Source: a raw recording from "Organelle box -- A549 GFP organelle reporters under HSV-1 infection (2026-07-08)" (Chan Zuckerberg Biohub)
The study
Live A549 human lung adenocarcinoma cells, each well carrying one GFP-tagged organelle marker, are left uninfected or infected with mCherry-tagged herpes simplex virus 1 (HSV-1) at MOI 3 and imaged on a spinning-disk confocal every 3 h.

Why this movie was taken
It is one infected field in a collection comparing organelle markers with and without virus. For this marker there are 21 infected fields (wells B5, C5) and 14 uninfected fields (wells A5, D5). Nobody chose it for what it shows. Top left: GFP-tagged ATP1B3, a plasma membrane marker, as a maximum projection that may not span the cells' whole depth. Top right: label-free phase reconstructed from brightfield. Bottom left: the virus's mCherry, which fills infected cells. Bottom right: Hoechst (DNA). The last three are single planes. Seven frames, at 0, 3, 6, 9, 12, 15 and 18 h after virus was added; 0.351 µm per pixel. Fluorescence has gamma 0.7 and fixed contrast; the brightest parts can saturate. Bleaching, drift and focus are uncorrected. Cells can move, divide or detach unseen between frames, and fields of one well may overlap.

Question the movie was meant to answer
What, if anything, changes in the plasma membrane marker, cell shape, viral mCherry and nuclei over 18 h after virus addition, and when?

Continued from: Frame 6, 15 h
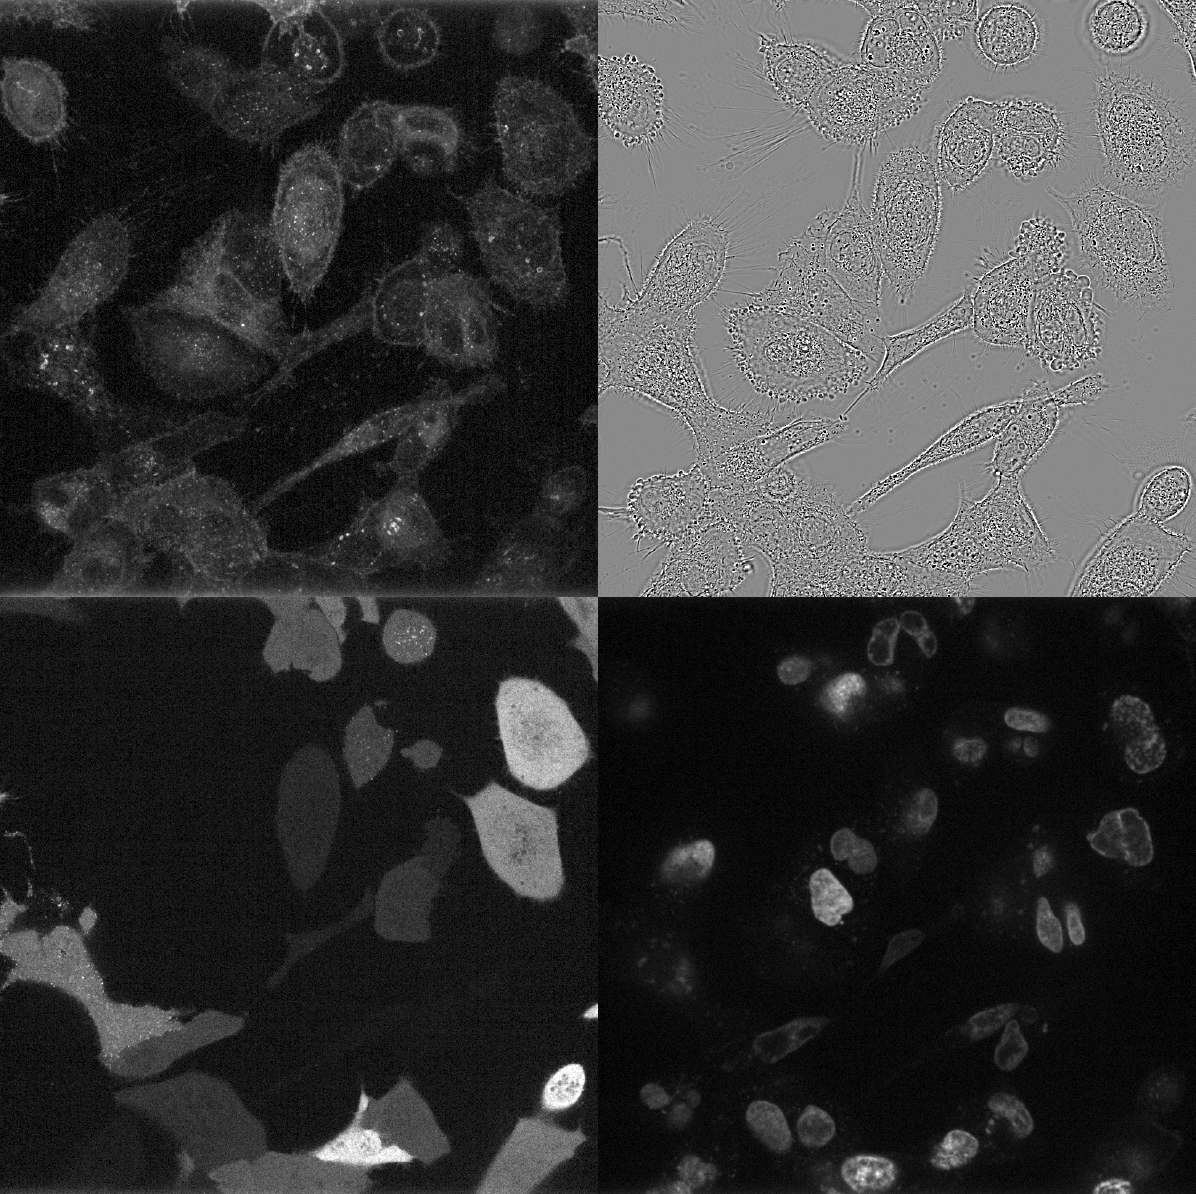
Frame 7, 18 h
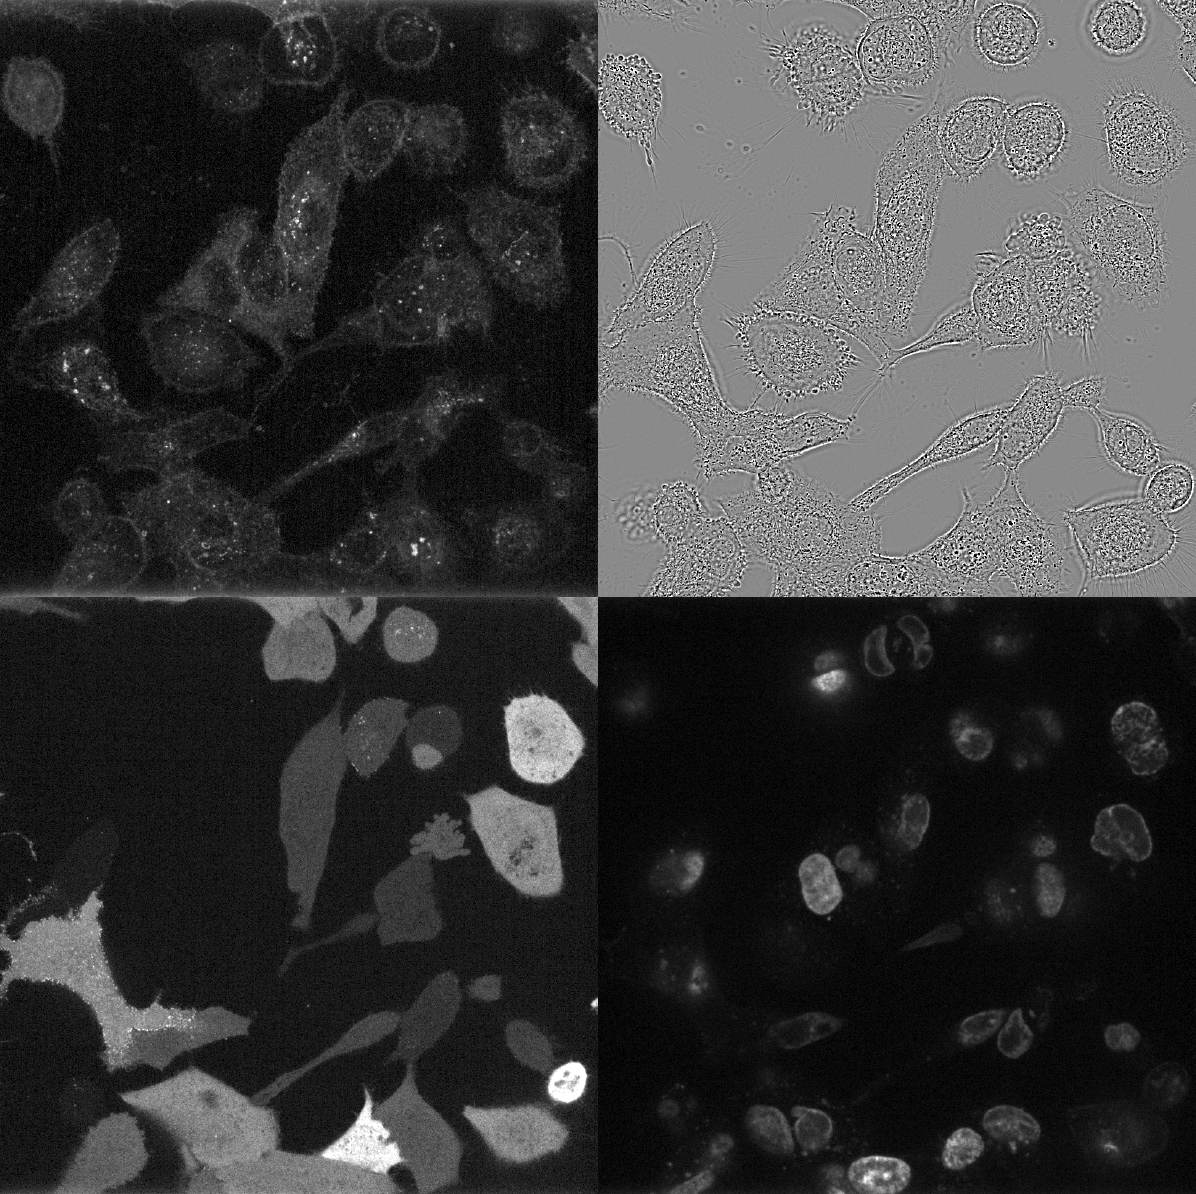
Infection has now reached most of the cells, though they still run on separate clocks. The spindle-shaped cells below the centre are now clearly mCherry-positive, including the one whose nucleus hollowed while its reporter was undetectable, and a large lower-edge cell has brightened strongly. A positive cell has also moved into ground that was empty at 15 h beside the bright vacuolated one. The late starters could reflect slow primary infection or spread from neighbours.

The upper right-edge cell has contracted, but the central positive cell has lengthened, so shape still doesn't track reporter level. In the large left-hand infected cell, mCherry puncta seen at 15 h are now denser along its contact with a neighbour. These could be viral assemblies heading for cell-to-cell spread, a route known for HSV-1 [PMC8704881], or degradative compartments. The lower right-edge cell has larger mCherry-excluding spaces in the cytoplasm beside its nucleus, among coarse ATP1B3 structures, so they are probably vacuoles or swollen membrane compartments.

ATP1B3 puncta are now more prominent inside several positive cells, suggesting altered endocytic or secretory traffic, while dim rims persist. Hollow nuclei persist in infected cells. One central-left cell stays mCherry-negative with a beaded, spiky margin, so reporter-positive infection isn't required for that change.

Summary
These A549 cells use Na⁺/K⁺-ATPase, with its ATP1B3 subunit, at the surface to control ion gradients and volume. HSV-1 takes over from the nucleus: viral genes are expressed in a cascade, replication compartments grow, and viral glycoproteins use the secretory route.

At 0–3 h the cells formed a patchy, migrating sheet without detectable mCherry. By 6 h many had rounded and one expressed mCherry. By 9 h about ten more did, including several that had rounded first, and some nuclei were DNA-poor inside. Between 12 and 18 h positive cells brightened, new ones appeared, and nuclei became hollow or strand-like, probably because replication compartments displaced chromatin. The sheet broke into rounded, spindle-shaped or angular cells. ATP1B3 stayed on dimming rims while coarse internal puncta grew prominent from 12 h. Its typical level over cells fell throughout, to about half by 9 h and a third by 15–18 h. The cells kept separate clocks, probably reflecting viral dose, start time or later spread.

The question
Viral mCherry is clear: absent at 0–3 h, in one cell at 6 h, in about a dozen at 9 h, and over roughly 70% of the cell area by 18 h. Shape changes strongly from 6 h: cell cover falls from 91% at 3 h to about 40% at 18 h, while three uninfected fields closed their gaps to 96–100% and kept dividing. Rounding often precedes visible reporter. Nuclear hollowing appears at 9 h and is clearest at 12–18 h in positive cells, once before the reporter shows. Hoechst dims in uninfected wells too, so its brightness is not a viral readout. ATP1B3 dims by about 69% by 18 h, as in two other infected fields, against 10–32% in uninfected ones, so bleaching alone does not explain it. Positive and negative cells dim alike, so it does not track reporter level. Reduced synthesis, degradation, cell shape and focus could contribute. Coarse puncta also recur in the other infected fields but not the controls. In other work HSV-1 lowers many surface proteins, probably by trapping them inside [PMC7539533]; ATP1B3 is not shown to be one of them.

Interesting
1. Rounding can reverse. The left-edge cell was round and dimly positive at 9 h but angular by 12 h; the lower right-edge cell contracted at 9 h and had re-spread by 15 h. Infected cells may rebuild adhesions. I am sure of the shapes, not the mechanism. Faster imaging with actin and paxillin markers would test this.

2. Nuclear remodelling can precede the reporter. The teardrop nucleus below the centre was hollow at 15 h with mCherry at background, and its cell was positive at 18 h. This is one cell in one plane. Pairing the reporter with an ICP4 or ICP8 marker would show whether replication compartments were already there.

3. mCherry puncta line the large left-hand infected cell's contact with its neighbour at 15–18 h. They could be viral assemblies for cell-to-cell spread, or degradative compartments. Staining for capsid, gE and LAMP1, with neutralising antibody to block free virus, would separate these.

4. The cell with clustered nuclear lobes or micronuclei is the central-left cell still mCherry-negative at 18 h. Innate DNA sensing might restrict infection, but this is one cell, and missed entry is simpler. Scoring many micronucleated cells for ICP4, with and without cGAS or STING, would test it.

